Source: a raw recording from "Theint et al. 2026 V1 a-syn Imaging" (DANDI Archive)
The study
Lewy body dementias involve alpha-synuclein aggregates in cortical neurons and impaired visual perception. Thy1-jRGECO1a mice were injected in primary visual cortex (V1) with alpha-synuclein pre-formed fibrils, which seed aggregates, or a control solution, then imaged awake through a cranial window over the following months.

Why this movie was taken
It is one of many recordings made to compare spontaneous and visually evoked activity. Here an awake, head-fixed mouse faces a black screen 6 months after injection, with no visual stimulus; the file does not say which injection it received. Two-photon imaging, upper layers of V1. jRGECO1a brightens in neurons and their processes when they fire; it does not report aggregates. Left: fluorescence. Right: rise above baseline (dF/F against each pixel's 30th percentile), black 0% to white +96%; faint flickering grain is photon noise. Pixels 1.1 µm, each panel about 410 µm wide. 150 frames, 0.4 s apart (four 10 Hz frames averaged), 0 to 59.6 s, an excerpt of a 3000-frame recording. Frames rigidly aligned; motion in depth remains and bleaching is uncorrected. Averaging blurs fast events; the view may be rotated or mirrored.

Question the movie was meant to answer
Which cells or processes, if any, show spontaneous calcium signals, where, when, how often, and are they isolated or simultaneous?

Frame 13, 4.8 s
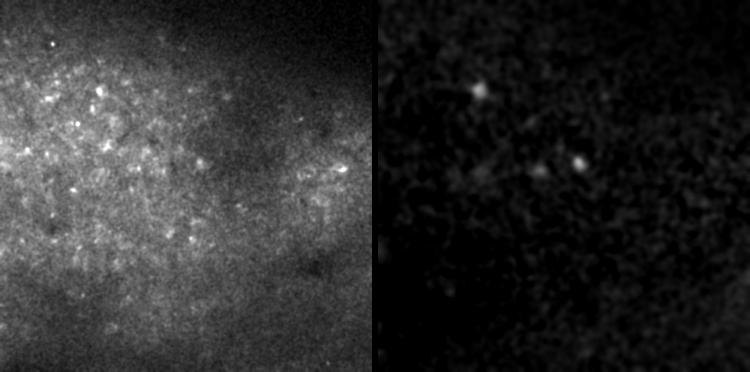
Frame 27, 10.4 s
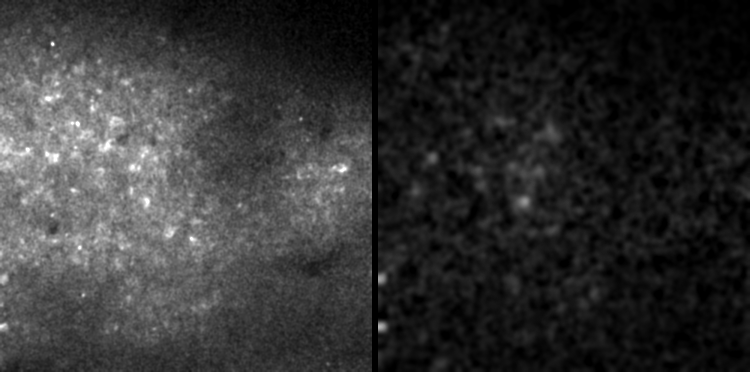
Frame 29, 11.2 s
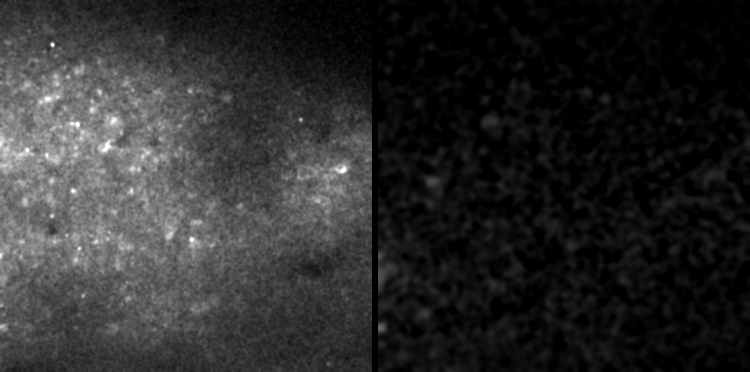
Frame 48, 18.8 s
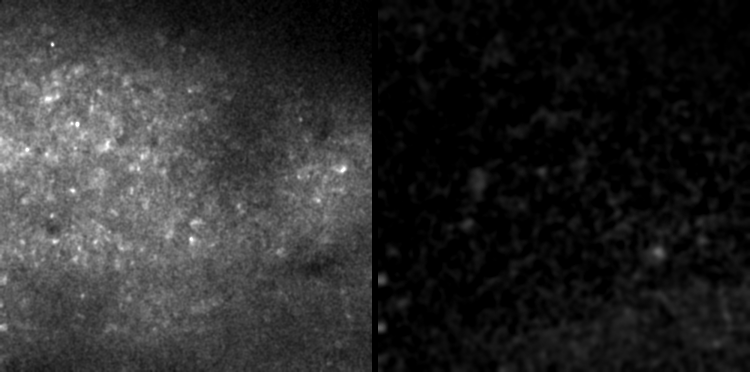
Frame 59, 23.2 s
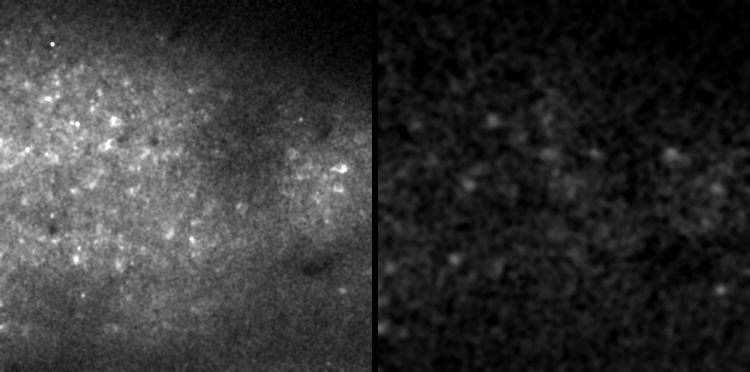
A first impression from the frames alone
A second set of cells, quiet at the group peak, fires just after it. At the 23.6 s peak the neuron beside the shadow and its neighbour are not raised. At 53.2 s the neighbour is not raised and the other cell only shows the decay of an earlier burst. Both become active within about 0.8 to 1.6 s of each group peak (24.4-25.2 s and 54.0-54.4 s), joined at 25.2 and 54.0 s by the same third source. A similar set is visible at 4.8 s, including a fourth source that returns at 54.0 s. This could be a stereotyped handover, for example surround inhibition followed by release, or two ensembles driven by successive phases of arousal or movement. The 4.0 s case is not a clean follower, because the neuron beside the shadow peaks with it.

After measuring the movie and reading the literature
A cell pair fires apart from group bursts
In a mouse's visual cortex two neighbouring neurons lit up about a second after each of two large bursts of other cells, but in another recording of the same patch they did not follow the one burst there and fired together without it, so a fixed order is not shown.

First, what is missing. A claim of ordered firing needs many bursts, 10 Hz timing and a behaviour trace. I had two bursts here and one in another recording of the same field, at 0.4-s resolution, with no behaviour. The one repeat came out against the order.

The first reader's observation is there. Two bursts at 23.6 and 53.2 s recruit nearly the same cells: 28 of the 29 sources active in the first are active in the second. The neuron beside the shadow (A) is flat at the first and reaches 1.29 at 24.4 s; at the second it is decaying from an earlier burst, falls to 0.17 and climbs back to 1.04 at 54.4 s. Its neighbour (B) is flat at both and rises two frames later. The third source joins weakly. Shifts stay below half a pixel and the rises are isolated spots, so these are calcium signals. Averaging cannot make such gaps; choosing this 60-s excerpt could have favoured them.

As a rule, 'the second set follows' does not hold up. Only 3 of 84 sources strictly follow both bursts. The excess is above chance for most tests (p 0.007-0.05) but 0.087 for A, on two events and cells chosen afterwards. A grating recording, rec_16235706, covers the same field. There 18 of 23 burst sources fire again and none of 56 others joins; afterwards 0 of the 3 followers and neither A nor B responds, although two other sources do. Two of three bursts were followed overall, so a coupling limited to darkness survives.

What does recur is membership. B is active at 4 of 7 A onsets, A at 5 of 6 B onsets, and both fire together once under gratings with almost no burst cells (1 of 23). At A's five onsets away from bursts 0-2 of 28 burst cells are active. I narrow the second group to this pair: the third source and G do not join it under gratings.

The pair tends to rise with a slight field-wide brightening (A ranks first of 84 and of 79 sources, B tenth and fifth), while the burst goes with a local flash. A dark corner shares part of that brightening, so it may be partly optical. Movement or arousal as its cause is inference. Inhibition then release is untested; A's decay into the second burst is slightly steeper than usual, one case only.

The nearest opened paper, PMC8376248, already reports recurring ensembles and about one-second sequences in awake mouse V1. Only the unconfirmed two-event order would be new. The source paper could not be opened, and the injection is unknown, so nothing here bears on synuclein.

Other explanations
1. Real but weak or state-dependent coupling from burst to pair: 2 of 2 main events, 0 of 1 gratings event, so 2 of 3 in all. This cannot be dismissed with three events. About 20%.
2. Surround inhibition then release: no dip is visible in A at frame 60 (0.05), but a silent cell cannot show one. A's decay into the second burst (1.37, 1.06, 0.37) is slightly steeper than its others (1.52, 1.34, 0.69; 1.29, 1.20, 0.50), which leans towards suppression but is one case and no test. After the gratings burst the surrounding field falls 3-14% for two frames without any later release in A or B; a shared dip of 7-10% also occurs at frame 98 there with no burst. About 7%.
3. Motion or focus: shifts below 0.5 px, no paired edges. About 2%.
4. Chance order of independent groups is part of the preferred account.

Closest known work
Nearest, PMC8376248 (passages opened): awake mouse V1 layer 2/3; co-active ensembles recur in spontaneous and evoked activity over days, and temporal sequences within about 1-s windows persist across days (Figure 4 supplement 3). Same: recurring separate co-active groups in both conditions. Differs: GCaMP6 mice without seeding, many events, no test of a small group following a large local burst. Left as new: only a two-event example of that order, unconfirmed.
PMC11015011 (passages opened): gratings activate some V1 neurons and inactivate others with faster decay; stimulus-evoked, no later release described in the passages read.
PMC8643497 (passages opened): fibril-seeded mice, somatosensory cortex, pairwise correlation raised during whisking only; no ordered groups in the passages read.
PMC10774145 (abstract only): ensemble stimulation in V1 suppresses cells beyond 30 µm. PMC6775252 (abstract only): developmental network events.

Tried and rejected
Depth motion: an unmasked correlation with the median image fell in follower frames but signed maps showed isolated bright cells. Repeat of following: failed, 0 of 1. Lagged correlation with the local flash: A 0.39 and B 0.43 at a lag of two frames in the main movie, near or below zero in the gratings movie; it rests on the two events. Correction to the first version of this report: the 'second set' is narrowed to the A-B pair, because C and G fail to recur with it, and those lags are two and three frames, not one and two.
Could not be run: 10 Hz order, all bursts in the full recording, a black-screen repeat of this field, behaviour, injection identity.
Raw-data handling: averaging four frames hides order within 0.4 s but cannot create gaps of 0.8 s or more; single-plane imaging, no projection; traces use the fluorescence panel, so the display baseline and clipping of the dF/F panel do not matter. The 60-s excerpt is 20% of the recording; if it was chosen for busy moments, event counts and the two-for-two order could be selected.

